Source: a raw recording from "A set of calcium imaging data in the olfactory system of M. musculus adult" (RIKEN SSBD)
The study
In vivo two-photon GCaMP imaging of sensory neuron cell bodies, their axon terminals in glomeruli, and mitral/tufted cells, comparing activity during nasal airflow (natural breathing, artificial sniffing or continuous flow) and during odors at several dilutions.

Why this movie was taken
It is one odor trial of many, not chosen for what it shows. The mouse is alive and tracheotomized, with artificial sniffing at one cycle per 0.6 s (inferred). GCaMP3 reports calcium in mitral/tufted cells, probably dendrites in glomeruli (inferred). Odor: octylamine 1:100 (inferred from the file label), for 12 s. Onset at about 55 s, so offset near 67 s, is inferred from sampled trials of the series, not recorded. Both panels show the same 382 x 24 µm strip, 0.66 µm per pixel. Top: gray fluorescence, fixed contrast, lightly smoothed. Bottom: dF/F against the mean of 48-53 s, 4 µm blur: black no change, red +30%, yellow +80%, white +150% or more, blue -25%, cyan -50%. 285 frames, 0.098 s apart, each the mean of 3 scans, cover 48.0-75.8 s of an 81 s recording. Detector offset is not subtracted; motion and bleaching are not corrected. No breathing trace is supplied.

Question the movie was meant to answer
Does calcium in this strip change around the odor period, and if so where, when and in what relation to the sniff cycle?

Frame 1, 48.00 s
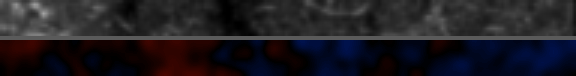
The strip probably crosses several glomeruli of the olfactory bulb, where the apical dendrites of mitral and tufted cells branch among sensory axon terminals. Each glomerulus gathers axons from sensory neurons expressing one receptor type. Their glutamate depolarizes the tufts, and calcium enters through NMDA receptors and voltage-gated channels, while periglomerular and other local interneurons restrain both terminals and tufts. In other work, airflow alone drives sensory axons in about half of glomeruli, to a degree that differs between them (PMC13116878), so each artificial sniff may pace the bulb before any odor arrives. Octylamine will test which tufts are excited or suppressed and whether they stay locked to the 0.6 s cycle; GCaMP3 smooths successive sniffs and shrinks their ripple, but need not erase it.

The dendrites are now at their pre-odor baseline. GCaMP3 outlines textured neuropil, a curved process and a brighter cluster at one end, separated by dim gaps that could be glomerular borders or vessels. Calcium lies only modestly above the reference mean in some patches and slightly below it in others. This patchiness could be spontaneous or sniff-driven activity, but noise or slight tissue movement would look similar, and one frame cannot reveal sniff phase.

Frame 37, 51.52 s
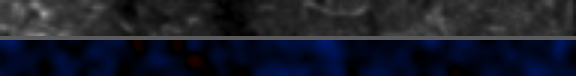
The mitral and tufted dendrites are already pacing with the artificial sniff before any odor, with no sustained calcium rise anywhere. In the bright cluster and in the neuropil beyond the curved process, calcium swings about 5% above and below its mean every 0.6 s; around the curved process the swing is about 3%. The near-uniform dip now is the trough between two beats, not inhibition. Such a rhythm in clean air fits the mechanical sensitivity of sensory neurons reported in other work (PMC13116878), though traces of odor in the airstream could add to it. The zones share the period but not exactly the timing: the neuropil beyond the curved process peaks a little ahead of the bright cluster, as differing input latency would produce.

The compartment between the dim gaps does not join the beat. Its dendrites instead show an isolated burst to about +16% near 50.1 s, which fades within about half a second, probably spontaneous activity shared by sister tufts of one glomerulus. The neuropil keeps its place to within a fraction of a micrometre through each beat, so lateral movement does not make the rhythm; small axial movement remains possible.

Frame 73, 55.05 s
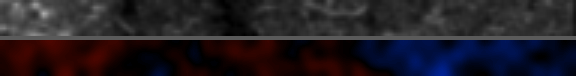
The mitral and tufted dendrites keep beating weakly with each sniff, and no sustained odor response has begun as the inferred onset arrives. Calcium in the bright cluster and beyond the curved process still rises and falls by about 5% every 0.6 s, and the tufts around the curved process by about 3%. Because the strong-textured neuropil beyond the curved process peaks slightly earlier in each cycle than the bright cluster, one zone can already be falling while the other is raised, as now, without either being excited or inhibited by octylamine.

The compartment between the two dim gaps follows its own slower course. It sinks to about 9% below its mean at 52.70 s, rises to about 9% above it by 53.19 s, and is back near baseline by 53.87 s. Its confinement between the gaps suggests one glomerulus, whose sister dendrites can be depolarized together through shared terminal input and electrical coupling. This small burst is probably spontaneous, since it does not recur with the sniff, though noise in dim tissue could contribute.

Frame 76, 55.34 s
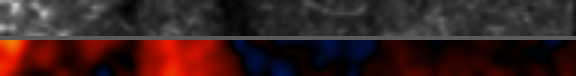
Tufts in at least two places are now taking up calcium together, probably on the first sniff to carry octylamine into the nose. In the neuropil between the two dim gaps, calcium lifts weakly at 55.15 s, then climbs to about a quarter above the mean by 55.34 s, locally a third. It fills that compartment and falls off at its edges, which supports the single-glomerulus reading. Dendrites at the outer end of the bright cluster rise in parallel, by about a third on average and up to +50% at the edge, while the rest of the cluster gains less than a tenth. Such selectivity fits receptor-specific terminal input better than a global movement, and the curved process stays in place.

Both rises are already larger than the pre-odor beat of about 5% and the compartment's own earlier bursts of about 9 to 16%. Because that compartment bursts irregularly without odor, a spontaneous contribution is still possible there. Beyond the curved process, calcium turns from below to barely above the mean only in the last step, too small to call a response. Around that process it stays slightly low, within its sniff-to-sniff range and no evidence of inhibition.

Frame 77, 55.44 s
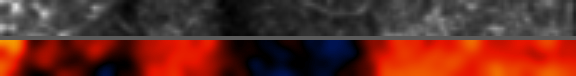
Mitral and tufted dendrites beyond the curved process have now joined in almost at once: calcium goes from near baseline to about +35% within one 0.1 s step, across roughly 130 µm of neuropil. The small upturn I called too weak to count was probably the foot of this rise. The spread suggests one large glomerulus or two neighbors, with sister tufts driven together by shared terminals, probably helped by electrical coupling and external tufted cells.

The rise stops sharply at the curved process, where the neuropil stays slightly below its mean, and the existing texture brightens in place, so bulk movement is an unlikely cause. Meanwhile, the compartment between the gaps reaches nearly a third above its mean, and the outer bright cluster about +40%. These zones led by one or two frames, 0.1 to 0.2 s. For the bright cluster this may reflect receptors reaching threshold sooner as odor builds within a sniff. The compartment's lead is less secure: in two repeat trials it rose well after the zone beyond the curved process. The rise exceeds the pre-odor sniff beat several-fold, favoring octylamine over airflow, but only one sniff is covered so far.

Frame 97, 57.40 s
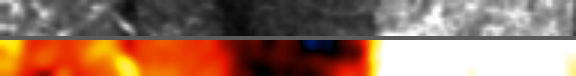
The dendrites beyond the curved process are now strongly and persistently driven, very probably by octylamine. Their calcium climbs in two sniff-sized steps, to about double by 55.73 s and to about +150% by 56.12 s, and stays there for two more sniffs. The dF/F scale saturates, but the fluorescence itself does not, and it implies about +180% by 57.40 s with a small dip between sniffs, so each sniff reloads calcium before the previous load is cleared. The compartment between the gaps stays raised at about +30 to +50%, so its response outlasts a single burst.

A thin oblique process beside that compartment is recruited later, visible from about 56.0 s and near +100% by 57.40 s; it could be a dendrite of one mitral or tufted cell. Most of the bright cluster, barely above baseline until 56.4 s, now steps upward with each sniff, to about +33% at 56.81 s and +46% at 57.30 s, with dips at 56.42 and 57.01 s one cycle apart. That is sniff pacing on a climbing baseline. The curved process holds its place and brightness but stands out less as light in its surroundings creeps up, so it shares none of this excitation. The neuropil around it remains near baseline, keeping the response selective.

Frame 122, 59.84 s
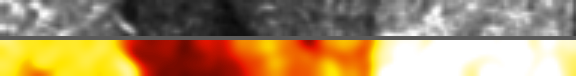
Dendrites in the neuropil around the curved process are now being recruited, about two to four seconds after the first glomerular responses. Calcium there lies within a few percent of its mean until 57.79 s, then climbs sniff by sniff, to about +15% at 58.08 s, +23% at 58.67 s, +33% at 59.26 s and +55% by 59.84 s as fine processes brighten. Weakly tuned receptors summing over sniffs, or release from local inhibition, could explain the delay. It is partly a matter of this trial: in two repeats the same zone first stepped up near 56.7 s, then again near 59.7 s. Glare from the strong zone is unlikely, since that zone is falling.

The compartment between the gaps wavers, from about +50% at 57.69 s to +20%, back to +44%, then to +15% at 59.55 s, perhaps through lateral inhibition or spontaneous fluctuation; it keeps no sniff rhythm. The bright cluster dips at 58.28, 58.87 and 59.45 s, once per sniff, and rebounds higher each time, to about +90%. The strongly driven dendrites pass their maximum near 58 s; their fluorescence implies a fall from about +180% to +155%, with a ripple at every sniff, probably the start of adaptation beneath the scale ceiling.

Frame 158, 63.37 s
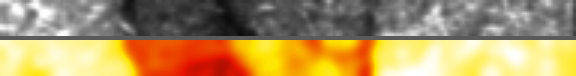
The odor-driven tufts are now on separate slow courses while all but one zone beats with the sniff. Dendrites in the bright cluster climb to peaks near +130% by 61.61 s, and the neuropil around the curved process peaks near +84% at 61.12 s, then levels off. Its margin beside the strong zone stays lower, further evidence against glare. Beyond that margin, the strongest tufts keep losing calcium: their sniff peaks slip from about +155% at 61.0 s to about +125% by 63.37 s, and their troughs to +93%, well before the inferred odor offset. Receptor adaptation or presynaptic inhibition of the terminals probably reduces their drive; bleaching alone fits poorly, given gains elsewhere.

Every 0.6 s, calcium swings by about 15% of baseline above and below its trend in the bright cluster and strong zone, and by about 12% around the curved process, two to three times the clean-air beat. The tufts around the curved process peak about 0.1 s after the other two zones in every cycle. Such fixed lags fit the glomerulus-specific input latencies seen in other work (PMC8059884) and cannot come from the whole tissue moving at once. The compartment between the gaps recovers from +15% to about +40% over roughly a second and then wavers without a steady beat, so its earlier fall was brief.

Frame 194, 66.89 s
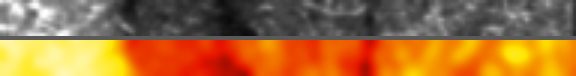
The strongest odor-driven dendrites are steadily losing calcium while still answering every sniff, before the inferred odor offset. Beyond the curved process, the sniff peaks step down by roughly 10% of baseline per cycle, from about +125% at 63.37 s to +75% at 66.40 s, and the troughs fall from +85% to about +40%. Bundled dendrites there dim in place without changing shape, so lateral drift is not the cause. Receptor adaptation or presynaptic inhibition of the terminals could reduce the drive. The preserved beat of about ±15% shows that odor still reaches the nose, which argues against an early offset.

Dendrites around the curved process decline only gently, with sniff peaks easing from about +79% to +70%; the low value now is a trough of their beat. They still peak about 0.1 s after their neighbors. The compartment between the gaps wavers between about +27 and +52%. The bright cluster holds peaks near +125% throughout, which argues against bleaching or a uniform loss of odor drive; its own terminals may adapt less, or local circuits may sustain its firing.

The curved process stands out again from about 65.7 s, because its surroundings dim while its own fluorescence creeps up. It has not moved, so this is probably a slow rise in its own calcium.

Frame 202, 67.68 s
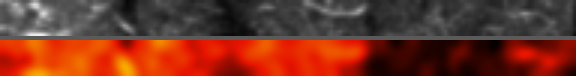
The mitral and tufted dendrites are losing their odor drive, as expected if octylamine left the nose near the inferred offset. All the sniff-locked zones answer one last sniff at about 67.0 s, and the next beat, due near 67.6 s, is missing everywhere. Dendrites beyond the curved process peak at +68% at 66.99 s, then fall to about +11% by 67.68 s, leaving only a raised patch at the far end. The tufts around the curved process peak about 0.1 s later, the same lag they kept through the odor, so it reflects their usual input latency rather than something special about the last sniff.

The bright cluster falls mostly after 67.28 s, from above +100% to about +43%; the oblique process beside it stays near +60%. Loss of terminal glutamate lets calcium be cleared, perhaps hastened by inhibition; half the signal goes within about 0.4 s, fast enough to resolve single sniffs. The compartment between the gaps bumps to +58% at 67.09 s, then returns to about +35%, losing little. The curved process sharpens without moving: its own fluorescence rises to nearly twice the pre-odor level while the surroundings dim, so this cell is gaining calcium as its neighbors lose it.

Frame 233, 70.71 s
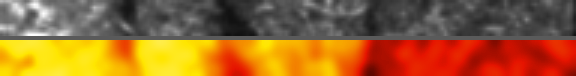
The bulb has entered a post-odor phase that differs by glomerulus. From 67.8 s, dendrites in the compartment between the gaps climb to about +70% by 68.07 s and +80% by 68.46 s, roughly twice their odor-period level, and mostly stay there. The curved process joins them: its fluorescence is more than double its pre-odor level by 68.3 s and later eases. Both look like off responses and both recur in two repeat trials; release from lateral inhibition or renewed terminal input as odor falls could drive them. In other work, a subset of mitral/tufted cells fires to drops in odor concentration (PMC6397952).

The formerly strongest dendrites instead sink just below baseline, by about 5 to 10% on average until 69.4 s, and their sniff ripple shrinks to about its pre-odor size. Lingering interneuron inhibition, depressed input or afterhyperpolarization could hold them down, but the dip is small. Their sniff peaks then grow, to +11% at 69.54 s and +24% at 70.22 s.

Tufts around the curved process fall to about +22% at 68.07 s, then regain peaks near +65%, and the bright cluster climbs from about +32% to +80%. Both beat with the sniff again, so residual odor may still reach the nose.

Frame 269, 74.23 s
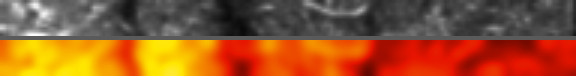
The post-odor activity is persisting rather than fading together, and each zone follows its own course. Dendrites in the compartment between the gaps crest near +94% at 71.30 s, then waver between about +60 and +80% without a sniff beat. Their off response therefore outlasts the inferred offset by seven seconds, longer than GCaMP3 decay alone should allow, so residual odor, continued terminal input or sustained local excitation probably keeps them active. The curved process also stays at nearly twice its pre-odor brightness.

The formerly strongest dendrites are gaining: their sniff peaks rise from about +33% at 70.81 s to +43% by 73.2 s, with troughs near +15 to +20%. The bright cluster holds peaks of about +82 to +86%, and only the tufts around the curved process decline, from peaks near +64% to about +53%. These three zones swing by about 9 to 12% of baseline around their trends every 0.6 s, around twice the pre-odor beat, and now peak almost together. Stronger beating than in clean air fits odor lingering in the nose, though heightened excitability after the stimulus would look similar. The neuropil keeps its position and texture, so movement explains little of this.

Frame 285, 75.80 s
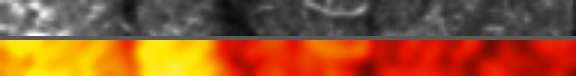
The dendrites are holding a raised post-odor state with the sniff rhythm on top. Beyond the curved process, calcium dips to about +17% at 74.72 and 75.31 s, one 0.6 s cycle apart, and peaks at about +42% at 75.02 and 75.60 s. The bright cluster swings between about +60 and +80 to +90% and the tufts around the curved process between about +35 and +50%, in step, as expected if each sniff still delivers airflow or residual odor to their terminals. The same beat has run through the recording at one period, so it is not a late novelty.

Dendrites between the gaps keep no such beat: they drift between about +65 and +70%, then rise to about +80% on average at the end, higher in their center. That argues against uniform axial movement and supports separate input timing or local inhibition, with their off response undiminished. Without a breathing trace, the beat cannot be tied to inhalation or exhalation. The mouse's own breathing goes through the trachea and would have to run at the sniffer's exact period to mimic it.

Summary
In the olfactory bulb, sensory axons sharing one receptor converge on a glomerulus and excite mitral and tufted dendrites, while local interneurons restrain both. GCaMP3 here reports the dendrites' calcium. Before odor (48.0-55.0 s), most zones already beat by about 3-5% with every 0.6 s sniff, while the compartment between the dim gaps only burst irregularly. At 55.15-55.44 s, the outer bright cluster, that compartment and the neuropil beyond the curved process rose almost together. The last became strongest, reaching about +150% by 56.12 s and an estimated +180% near 57.4-58 s, then declined steadily. Most of the bright cluster climbed from 56.6 s to about +130% at 61.6 s, and tufts around the curved process joined at 58-60 s. After a last odor-driven beat at 67.0 s, the strongest zone fell to baseline and slightly below (to 69.4 s), whereas the compartment between the gaps and the curved process rose above their odor-period levels. All zones were still raised at 75.80 s. Terminal drive, adaptation and lateral inhibition probably shape these courses, but none was measured directly.

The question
The movie answers it largely. Calcium clearly changes around the odor period: several zones rise at 55.2-55.4 s, their strengths and timing diverge, and they split again after 67 s. Two repeat trials show the same main courses, including the off responses. Attribution to octylamine is strong but still rests on an inferred onset without a blank. The sniff relation is also clear: at a period of 0.602 s, the bright cluster, the zone beyond the curved process and the tufts around that process beat before (about ±3-6%), during (±12-16% at 60-67 s) and after odor (±9-12%). During odor the tufts around the curved process peak about 0.1 s after the others; after it the three nearly coincide. The compartment between the gaps shows almost no locking. Without a breathing trace, the beat cannot be assigned to inhalation or exhalation. Lateral movement stays below about 0.3 µm and zones differ in phase, so movement does not explain the rhythm; small axial shifts were not measured.

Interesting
1. Dendrites between the gaps were about twice as active after the inferred offset (about +80% from 68.46 s) as during the odor (about +37%), and the curved process doubled its fluorescence with them. Both recur in two repeats, so I am confident in the rise, less in its cause: release from lateral inhibition, renewed terminal input, or the signaling of concentration drops known from some mitral/tufted cells (PMC6397952). Imaging terminals with a second indicator, with measured odor concentration and local GABA blockade, would separate these.

2. The strongest zone faded by about 10% of baseline per sniff late in the odor while its beat persisted, and the bright cluster held peaks near +125%. Zone-specific receptor adaptation or presynaptic inhibition could explain this; confidence is moderate. The later undershoot was only about 5-10% and weaker in the repeats. Varying odor duration while imaging terminals, with and without GABA-B blockade, would test the fade; other work suggests suppression of these cells largely survives that blockade (PMC8578712), so the undershoot may need a different cause.

3. The sniff beat preceded the odor, strengthened during it, and returned larger than before once the odor had left, with one beat missing near 67.6 s. Airflow-sensitive terminals could give the first part and residual odor the last. Blank trials with clean air, a flow trace and a pause in sniffing would test this. The late recruitment around the curved process is less secure in timing: repeats began near 56.7 s, but all trials stepped up near 59.7 s.

